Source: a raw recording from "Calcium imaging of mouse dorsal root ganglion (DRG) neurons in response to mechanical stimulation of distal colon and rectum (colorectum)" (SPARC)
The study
The authors harvest mouse colorectum with its spinal nerves and DRGs still attached, keep it in 32–34°C Krebs solution, and record ganglion neurons while stimulating the colorectum mechanically or chemically, to characterise colorectal afferents and locate them among the ganglia.

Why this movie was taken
It is one of many routine recordings, not chosen for what it shows. It films an L6 DRG of mouse 20200312 (female, 21.7 weeks, zymosan group). VGLUT2 sensory neurons express the calcium sensor GCaMP6f (brighter when calcium rises). The file name suggests graded colorectal distension, probably steps from 15 to 60 mmHg; onset times are not recorded. Only a small share of a ganglion's neurons serve the colon. Top: widefield fluorescence, reduced in size. Bottom: the same field, aligned, showing each spot's rise over baseline relative to its surroundings (black none, white 4%), lightly smoothed in space and time. It hides field-wide changes; movement, focus shifts or drifting debris can light it up, and rings or crescents during shifts are probably dust. 175 frames, 0 to 34.8 s, one kept in 12, so brief events can be missed. Scale unknown.

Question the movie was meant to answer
Do any neurons in this ganglion change their calcium signal during colorectal distension, and if so, where and when?

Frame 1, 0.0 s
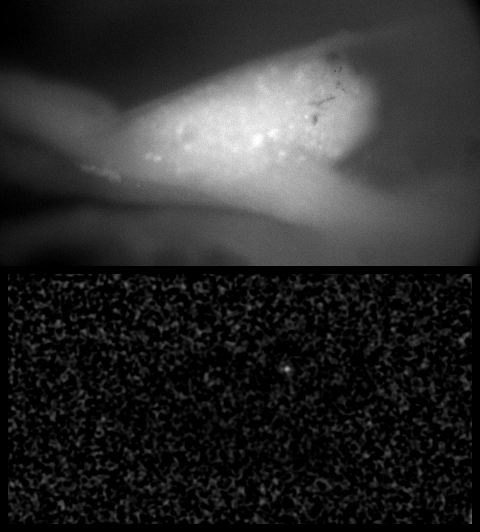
The L6 ganglion holds the cell bodies of sensory neurons, each sending one axon branch toward the periphery and another toward the spinal cord. Here it is the bright, tapering body continuous with dimmer nerve or root tissue, and its glow is the resting GCaMP6f fluorescence of many VGLUT2 neurons, much of it out of focus. The brighter round spots are probably somata with more indicator or higher resting calcium, so brightness alone does not mean firing.

In colorectal afferents, wall stretch opens mechanically gated channels in the endings. Spikes travel along the axon and can invade the soma, where voltage-gated calcium channels open and GCaMP6f brightens within a fraction of a second, then fades more slowly as calcium is cleared. Distension should therefore pick out the few colon-serving cells, and their thresholds could show which pressures they encode. Zymosan is used elsewhere to inflame the colon and sensitise such afferents, but one recording cannot test that.

At the start, the ganglion is mostly quiet relative to baseline. One compact spot within the ganglion body is already raised, consistent with a single neuron with elevated calcium. It might be spontaneously active, recovering from earlier firing, or already driven by distension; with no onset time, and from one frame, I cannot tell.

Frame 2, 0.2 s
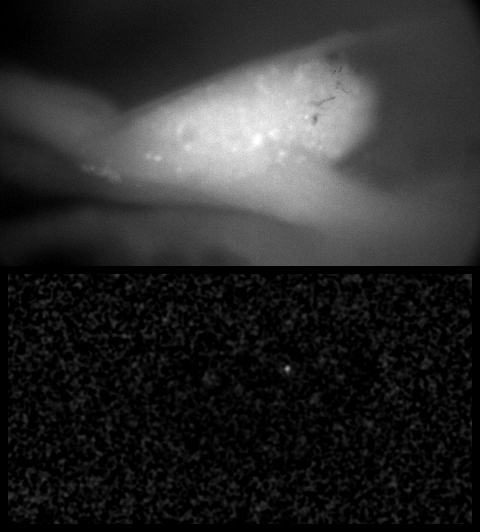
The same single neuron keeps its calcium raised, and no other cell has clearly joined it. Its spot stays compact and in the same place within the ganglion body, at about the same strength, while the surrounding speckle weakens. That makes random noise a less likely explanation, although temporal smoothing partly links frames this close together. The spot does not coincide with one of the brightest resting somata, so this cell stands out by its change from baseline and not by its indicator content.

A signal that holds for 0.2 s fits either continued firing, with calcium entry balancing clearance, or the slow tail of an earlier burst, since calcium often takes longer than this to leave a sensory soma. A faint, diffuse patch elsewhere in the ganglion is too close to the flicker to count as a second responder. The weaker speckle is probably a smoothing effect at the start of the record, not neurons quietening.

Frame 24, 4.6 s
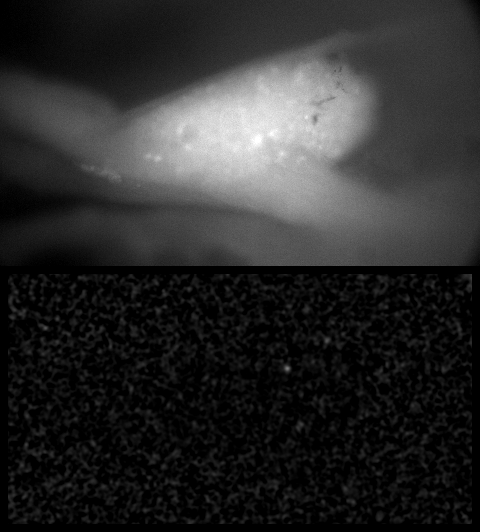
The same neuron probably fires with varying intensity: its calcium signal sinks from about 1 s to roughly half its starting level at 1.6 to 2.4 s, never quite reaching rest, then recovers by 3.2 s and is still raised at 4.6 s. Clearance alone could explain the fall, but not the recovery, which needs new calcium entry. This weakens the earlier option of a single slow tail. Irregular ongoing discharge would fit, as would renewed drive from the colon wall, and without onset times I cannot separate them. The ganglion hardly moves here, so a tissue shift is an unlikely cause.

Two other sources act briefly. A broad patch beside the first neuron brightens at 0.4 to 0.8 s, about as strongly as that neuron, and is gone by 1.0 s, which fits a short burst in a deeper, blurred soma. A compact spot toward the ganglion's blunt end rises at about 3.6 s, peaks at 4.2 s and is fading at 4.6 s. It lies near dark flecks on the surface, but they stay still while its fluorescence climbs by a few per cent, so a neuron firing briefly is the better reading.

A faint spot near the lower margin also flickers on at about 4 s. The ganglion shows no coordinated recruitment, only scattered discharge.

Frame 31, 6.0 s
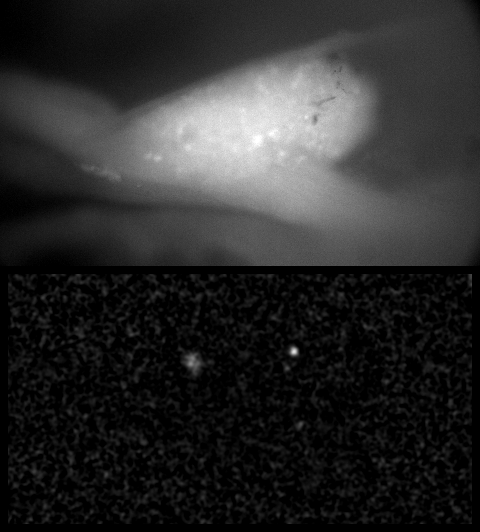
Two more sources in the ganglion switch on almost together, probably as spikes reach their somata and calcium enters. Between 5.6 and 6.0 s a compact spot rises sharply beside the first neuron, and a broader patch rises in the narrower part of the ganglion. The compact one is probably a neuron near the focal plane. The broad one could be a deeper soma blurred by overlying tissue, or several neighbouring cells. The first neuron peaks at about 5.4 s, is still visible at 5.8 s and is faint at 6.0 s, so the new spot is a separate cell, not the first one shifted.

At 5.4 to 5.6 s the whole ganglion gives a slight tug, as if pulled through its nerve. A shift that small would change the local fluorescence by well under one per cent, whereas the compact neuron gains about 7 per cent by 6.0 s, so movement does not create the signal. The tug does make a shared drive from a moving colon wall more likely, perhaps the start of a distension step, although the pressure itself is not recorded.

Another spot near the ganglion's lower margin, among bright resting somata, strengthens from 4.6 s, peaks at about 5.6 s and weakens by 6.0 s. It and the first neuron were active before the tug and quieten after it, so the stimulus is not simply recruiting every active cell.

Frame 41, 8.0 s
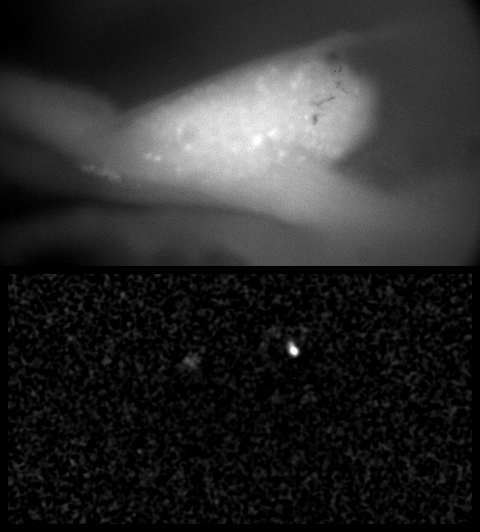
The two sources that switched on together now part ways. The compact neuron strengthens to the top of the display range by about 6.4 s and stays there through 8.0 s, whereas the broad source peaks at about 6.4 s, then fades to a faint patch. The fading fits a brief burst followed by calcium clearance. The unprocessed fluorescence is not limited by the display ceiling: the compact neuron holds at about 10 per cent above its quiet level from 7 to 8 s, so entry and clearance are roughly in balance and it has probably kept firing. If colon stretch drove both, they could be slower- and faster-adapting afferents, but that is a guess.

The compact signal lengthens toward one side, with a second maximum at its edge that builds from about 6.6 s, a second after the soma switched on. A faint streak beyond it shows between about 7.0 and 7.6 s. The ganglion scarcely moves in this interval, so this is probably real calcium, either in the neuron's axon stem or in an adjoining cell; the delay slightly favours an adjoining cell. The first neuron and the lower-margin spot have returned to the flicker, with no wider recruitment.

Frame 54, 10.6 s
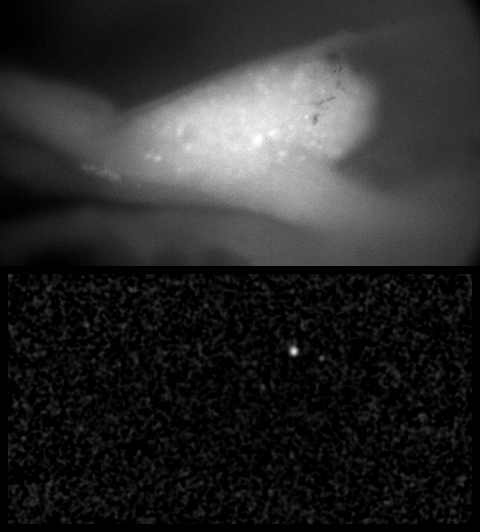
The compact neuron is now losing calcium, probably because its firing has slowed or stopped and clearance has overtaken entry. Its unprocessed fluorescence sags only slightly from 8 to 10.2 s, then falls quickly, so that at 10.6 s the spot is smaller and dimmer though still clearly raised. The strong phase therefore lasted about five seconds, starting with the slight tug on the ganglion. An earlier protocol of this kind held each pressure step for 5 s (PMC6513768), so a response to one distension step fits well, although the release itself is not recorded here.

Its extension fades with it, leaving a round spot, as expected if an axon stem or adjoining cell is clearing its calcium. The broad source lingers until about 9.0 s and is lost in the flicker by 9.8 s, so its response ends before the compact neuron's.

A tiny, weak spot appears near the dark flecks by 8.8 s, peaks at about 9.2 s and is still there at 10.6 s. It stays round while the flecks keep still, and the ganglion's small movements cannot account for its rise of almost 2 per cent, so it is probably another neuron firing weakly. Activity remains confined to a few cells.

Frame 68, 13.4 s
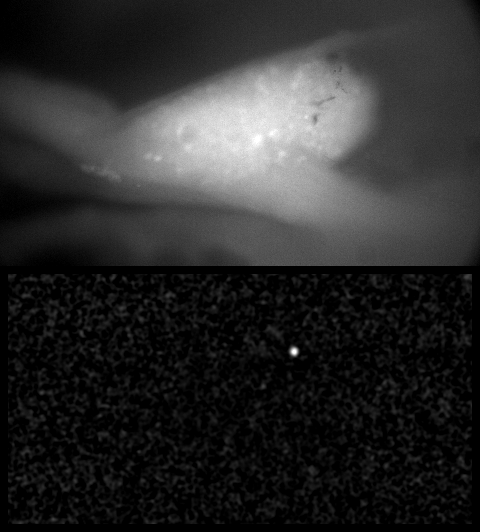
The compact neuron clears its calcium and then fires again. Its signal drops from clearly raised at 10.6 s to a trace at 11.6 s and is almost lost in the flicker at 12.0 s. It is visible again at 12.4 s and back at the display ceiling by 13.0 s, where it stays at 13.4 s. The spot returns round and in the same place, so this is renewed calcium entry driven by spikes.

The restart comes about 6.7 s after the first onset. The whole ganglion also dips very slightly at about 12 s and then settles back. That is weaker than the earlier tug and would not be convincing alone, but together with the timing it hints at a second step of colon stretch. Spontaneous bursting remains possible.

Clearance over a second or two matches the 1 to 2 s in which GCaMP6f returns to baseline in such somata (PMC6513768), so the earlier plateau of several seconds was probably maintained by repeated firing.

The broad source does not clearly join in this time; if the drive is shared, it adapted or lost sensitivity after the first response. A small bright resting soma deeper in the ganglion shows a faint trace from about 10.4 to 12 s, perhaps a few spikes. The tiny spot near the flecks has faded, as a short weak burst would.

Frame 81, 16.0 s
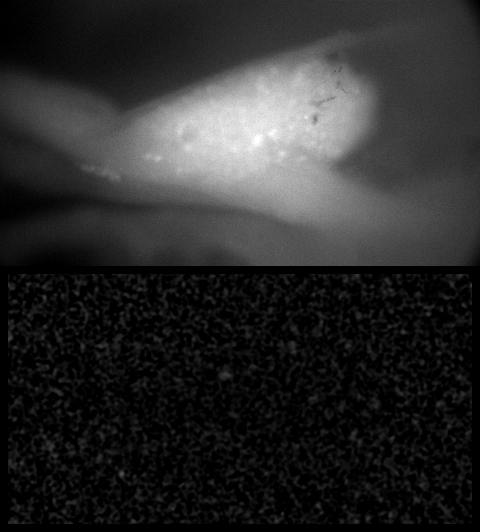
The compact neuron ends its second bout and clears its calcium again. Its signal holds at the display ceiling through 14.2 s, falls by 14.8 s, and is almost lost in the flicker at 16.0 s. This bout keeps it at the ceiling for little more than a second, against about four in the first, so it probably fired for less time. If a stretch began near 12 s, the cell is adapting sooner than before. Its recovery again takes a second or two, which fits the same clearance machinery working after spike-driven entry stops.

Two weaker spots deeper in the ganglion body take turns. One lies at the small bright resting soma that left a trace at 10.4 to 12 s; it rises again from 13.4 s, is clearest at about 14.4 s and is gone by 15.6 s. The other appears by 15.0 s and lingers faintly at 16.0 s. Each keeps its place for several frames while the ganglion stays still, so both are probably neurons firing briefly. Their staggered timing looks more like independent discharge than one shared distension step, though different thresholds could also stagger them.

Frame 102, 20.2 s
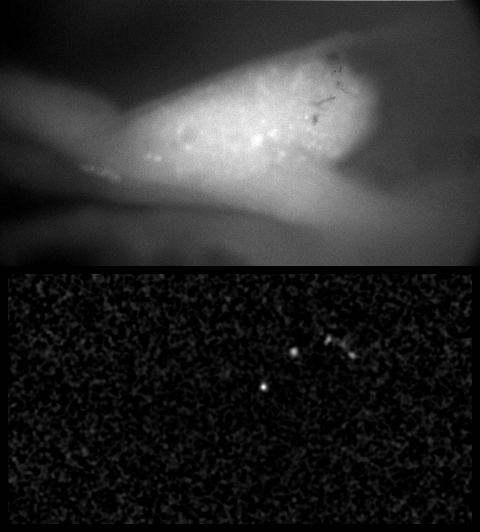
After a near-silent moment at 16.8 s, a few neurons fire again just as the whole ganglion is pulled. At 18.4 to 18.6 s the tissue jerks and settles in a shifted position, which it holds to 20.2 s. That is what a stronger stretch of the attached colon would do, and probably marks a distension step, although a contraction of the colon could pull in the same way.

The compact neuron starts its third bout at once: a spot at exactly its earlier place rises from 18.6 s, is near the display ceiling at 19.6 s and is already dimmer at 20.2 s. It answers again but adapts within about two seconds. The neuron at the small bright resting soma, already flickering weakly at 18.0 s before the jerk, climbs from 19.2 s and stays high through 20.2 s, a slower and more sustained response.

An elongated patch deeper in the ganglion appears at 17.2 s and fades by 18.4 s. It sits where the broad patch flashed at 0.6 s, so the same out-of-focus soma probably fired twice.

Near the dark flecks a broken strand appears from 19.0 s. Its diffuse middle may be movement, but its two ends are compact: one flashes from 19.6 to 20.4 s at the place of the 4.2 s spot, and the other first rises slightly at 18.8 s and is strengthening at 20.2 s. Both brighten several times more than the shift can explain, so they are probably neurons.

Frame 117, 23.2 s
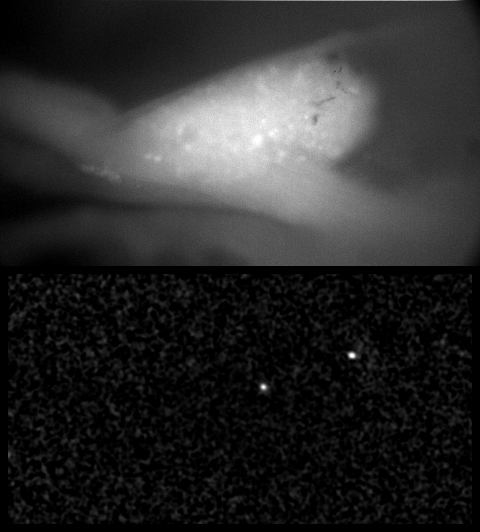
Two neurons now probably hold their calcium high together while the ganglion stays in its pulled position, and a third clears. The neuron at the small bright resting soma keeps its unprocessed fluorescence flat at about 5.5 per cent above rest from 20.2 to 23.2 s. That is longer than the second or two clearance took in the compact neuron, so repeated firing is probably sustaining it. The compact neuron fades to a faint patch by 20.8 s and is essentially lost by 21.6 s, although the pull continues, so it behaves as a rapidly adapting afferent on this occasion.

By the dark flecks, most of the strand disappears, but the end that had begun to brighten persists as a compact spot, climbs from 20.8 s, and sits at the display ceiling from about 21.4 s at some 8 per cent above rest. The tissue is steady by now, so a shifting fleck cannot explain this climb; it is probably a neuron that began firing weakly with the jerk and built up over three seconds.

The overlap fits sustained colon stretch driving two slowly adapting afferents. Their delayed and unequal rises could reflect different thresholds or positions in the colon wall, though independent discharge is not excluded. Other neurons show no clear recruitment.

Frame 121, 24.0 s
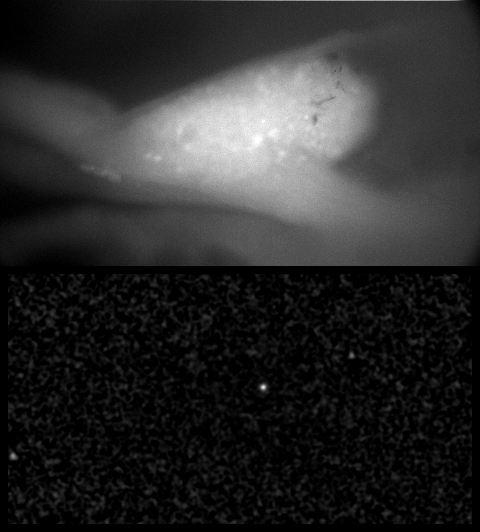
The neuron by the dark flecks stops firing as the pull on the ganglion ends. Its calcium stays strong to 23.2 s and drops to a trace by 24.0 s, and at 23.4 to 24.0 s the tissue slides back toward its former position. The shift had lasted about five seconds, the length of a pressure step in an earlier protocol of this kind (PMC6513768), so the cell probably responds to colon stretch and falls silent on release. Its fluorescence drops from about 8 to 3 per cent above rest in under a second, a quick clearance that fits a modest calcium load.

The neuron at the small bright resting soma behaves differently. It holds its calcium near the top of the display to about 23.6 s and is only slightly lower at 24.0 s, some four seconds in all. It may still be firing after release, or may clear calcium more slowly, so its link to the stretch is looser.

In the narrower part of the ganglion, a faint, broad patch appears at 22.8 s and is gone by 24.0 s. It lies where the broad source fired at about 6.4 s, so the same deep, blurred soma has probably given a weaker burst. A new spot at the field's edge lies away from the ganglion body, so drifting debris is likelier than a sensory soma.

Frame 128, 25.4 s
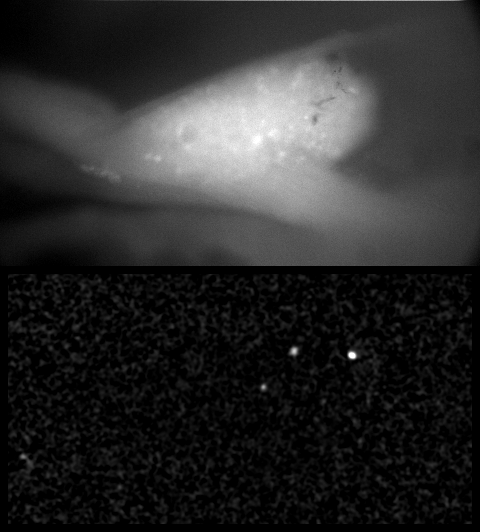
The neuron by the dark flecks and the compact neuron switch on together as the ganglion is jerked again. The movement at 25.0 s is the sharpest so far and comes about 6.5 s after the previous jerk, which fits the next, probably higher, step of colon stretch. The fleck neuron dwindles to a trace by 24.4 s, strengthens at 25.0 s and reaches the display ceiling by 25.2 s; a round bright spot now also shows there in the raw fluorescence. The shift could change the local fluorescence by at most about half a per cent, whereas this cell gains more than 6 per cent within two frames, so it is a spiking soma and not a moving fleck. It also starts much faster and harder than in its first bout, as expected of a high-threshold afferent under stronger stretch.

The second source, a hint at 25.0 s and climbing through 25.4 s, lies exactly where the compact neuron fired before. It is the same cell in a further bout, dimmer than its first.

Meanwhile the neuron at the small bright resting soma goes on fading gradually through the jerk, so it does not follow this stimulus: its firing has probably slowed or stopped and clearance is winning. The edge spot drifts along, supporting debris.

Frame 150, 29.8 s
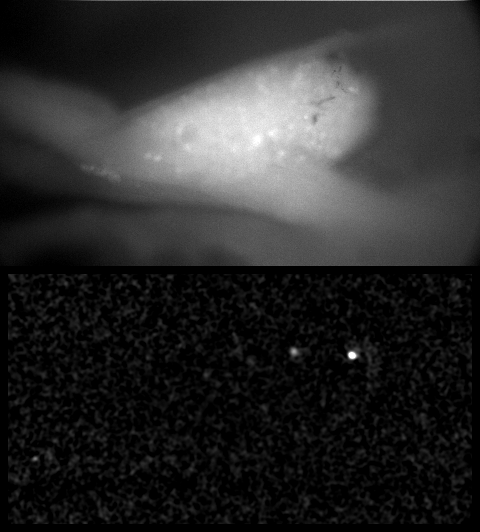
The neuron by the dark flecks is now in the longest strong response of the record, at the display ceiling in every frame from 25.4 to 29.8 s, while the ganglion stays in its pulled position. Its unprocessed fluorescence, which the ceiling does not hide, climbs to about 17 per cent above rest by 27 to 28 s and sags to about 14 per cent by 29.6 s. Repeated spikes are therefore sustaining calcium entry through the stretch, with slight adaptation. Its spot stays round and fixed; the faint arc along the nearby blunt margin is probably slight movement.

The compact neuron behaves differently under the same pull. It weakens at 26.8 s, is barely above the flicker at 27.4 to 27.6 s, returns by 28.0 s and holds at a lower level to 29.8 s, which fits two bursts within one stretch. A local contraction of the wall, or irregular firing of the ending, could break the response.

Meanwhile the neuron at the small bright resting soma finishes clearing by about 27.6 s, and a weak spot returns briefly near 28 s at the lower-margin site active at 5.6 s.

Sustained colon stretch driving a slowly adapting afferent alongside an intermittent one is now the better reading, though the pressure remains unrecorded. No wider recruitment appears, and the edge spot's steady drift confirms that it is not a fixed soma.

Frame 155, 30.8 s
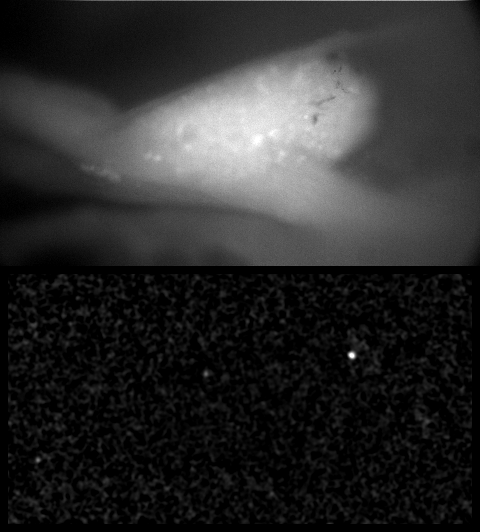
Both stretch-following neurons begin to lose calcium as the ganglion is let go. At about 29.8 s the tissue snaps back to its earlier position, nearly five seconds after the last jerk, as release of a distension step would make it do. The compact neuron fades from 30.0 s and is lost in the flicker by 30.6 s. The neuron by the dark flecks looks unchanged at the display ceiling, but its unprocessed fluorescence falls from about 14 per cent above rest at 29.6 s to about 8 per cent at 30.8 s. Clearance is already winning and its firing has probably slowed sharply or stopped; the slight shrinkage of its spot is the visible edge of that fall.

Two cells with different firing patterns turning down at the same moment, with the release of the pull, is stronger evidence for a shared drive from the colon than either onset alone.

Toward the ganglion's narrower part, a weak compact spot emerges at about 30 s and is clearest at 30.6 s. It outlasts the snap, so it may be another neuron beginning to fire, perhaps out of focus, but it is weak enough to stay a candidate. A fainter neighbour barely exceeds the flicker and does not last.

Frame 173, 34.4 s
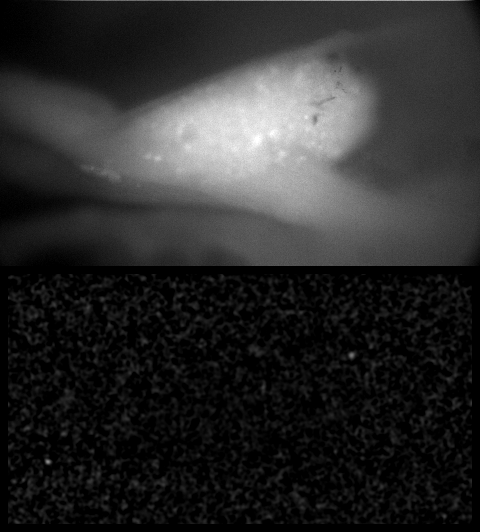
The neuron by the dark flecks is winding down its long response, probably because firing has slowed or stopped and calcium clearance now exceeds entry. Its fluorescence goes on falling, from about 8 per cent above rest at 30.8 s to about 5 per cent at 32.0 s, then flattens near 3 per cent and is still faintly raised at 34.4 s. A fast fall followed by a low shoulder fits a large calcium load: in other sensory neurons, a shoulder or plateau on the falling limb reflects mitochondrial buffering of calcium (PMC3481352). Occasional remaining spikes would look similar. After its shorter bout the same cell also paused at about 2 per cent before firing again, so a low residue is not unique to the long bout, though the initial fall was quicker then.

The weak spot toward the narrower part breaks into traces by 31.4 s and is gone by 32.0 s, leaving it unconfirmed as a neuron. No other soma clearly joins, and the ganglion stays close to its resting position. With the pull gone, the ganglion falls almost silent, which supports the reading that the two strongest responders were following the colon.

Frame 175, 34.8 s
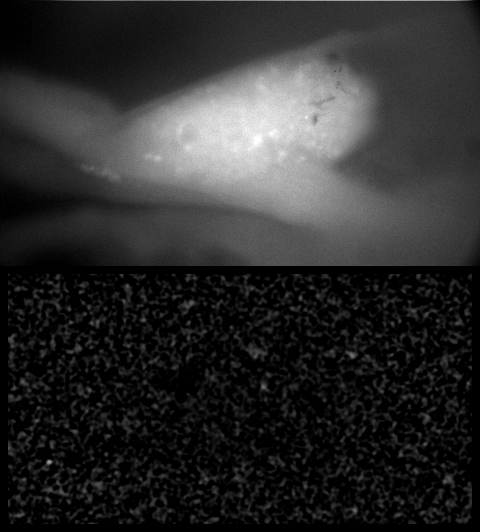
The neuron by the dark flecks has not quite finished clearing the calcium from its long bout. Its spot is still compact at 34.6 s and hard to pick out at 34.8 s, mainly because the flicker grows when the smoothing runs out of frames; its fluorescence remains about 3 per cent above rest, nearly five seconds after the fall began. Slow release of stored calcium or a few late spikes could hold it there.

Deeper in the ganglion body, two known sites brighten again at 34.6 s and hold at 34.8 s. The small spot is the neuron at the small bright resting soma, and the broad patch lies where out-of-focus bursts appeared at 0.6 and 17.4 s. Both rise while the ganglion is almost still and several seconds after the last pull, so they are probably spontaneous or delayed discharge, but the record ends before this can be tested.

Over the whole record, a handful of neurons changed their calcium while most of the ganglion showed no local rise, as expected when few cells serve the colon. The compact and fleck neurons turn on, and in part off, with tugs on the ganglion, which makes distension their likely drive. The others keep their own times.

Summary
Spikes from peripheral endings can invade a sensory soma, open voltage-gated calcium channels and brighten GCaMP6f until calcium is cleared. Here a few neurons show this while most of the ganglion shows no local rise. One neuron is active from 0.0 s and falls silent at about 6 s. Beside it, a compact neuron fires from 5.6, 12.4, 18.6 and 25.0 s, with a break near 27.5 s in the last bout. A broad, deeper source fires with its first bout and weakly near 23 s. The neuron at a small bright resting soma is weakly active at 10.4–12, 14.4 and 18 s, strong at 19.6–24 s, clears by 27.6 s and stirs again at the end. The neuron by the dark flecks starts weakly at 18.8 s, is strong at 21–23.4 s and again at 25.0–30 s, then decays. The whole ganglion is tugged slightly at 5.5 s and perhaps near 12 s, then clearly at 18.5 and 25.0 s, sliding back at about 23.6 and 29.8 s.

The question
Probably yes. Calcium changes in at least four neurons within the ganglion body: the first, the compact one, the one at the bright resting soma and the one by the flecks. The 0.0, 8.0, 20.2 and 25.4 s frames show them. The pressure is not recorded, but the tugs come about 6.5 s apart, the two clear ones are held about 5 s, and they are the largest. That matches ascending 5 s steps of 15 to 60 mmHg in an earlier protocol (PMC6513768). Two other distension recordings of this ganglion show similar jerks, and a recording with luminal shear flow does not. On this reading the compact neuron responds to every step, like a low-threshold afferent, and the fleck neuron only to the upper two, like a high-threshold one. Both turn down on the last release. The bright-soma neuron is less tightly linked, and the first is active before any tug. Movement itself predicts fluorescence changes of about half a per cent or less at these cells, against 3 to 15 per cent seen. Colon contractions could also tug the nerve, a field-wide response would be hidden, and the drifting edge spot is debris.

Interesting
First, the compact neuron's response weakens over successive bouts, although the pull grows. Adaptation of its ending or depletion after repeated stretch could explain this, as could a shared inflammatory change. Confidence is good that one cell returns and moderate that distension drives it; it also brightens in the shear recording, so it may sense both stimuli. Record pressure with the images and repeat the steps in random order.

Second, the neuron by the flecks falls quickly after release but keeps a shoulder about 3 per cent above rest nearly five seconds later. Mitochondrial buffering, which gives such shoulders in other sensory neurons (PMC3481352), or residual spikes could explain it. The shoulder is clear, the cause is not. Evoke spike trains of known length, with and without blocking mitochondrial uptake.

Third, an extension grew from the compact neuron between 6.6 and 10.4 s, about a second after the soma, without matching movement. It could be the axon stem or an adjoining cell; confidence is moderate that it is calcium and low for which. Faster confocal imaging would test this.

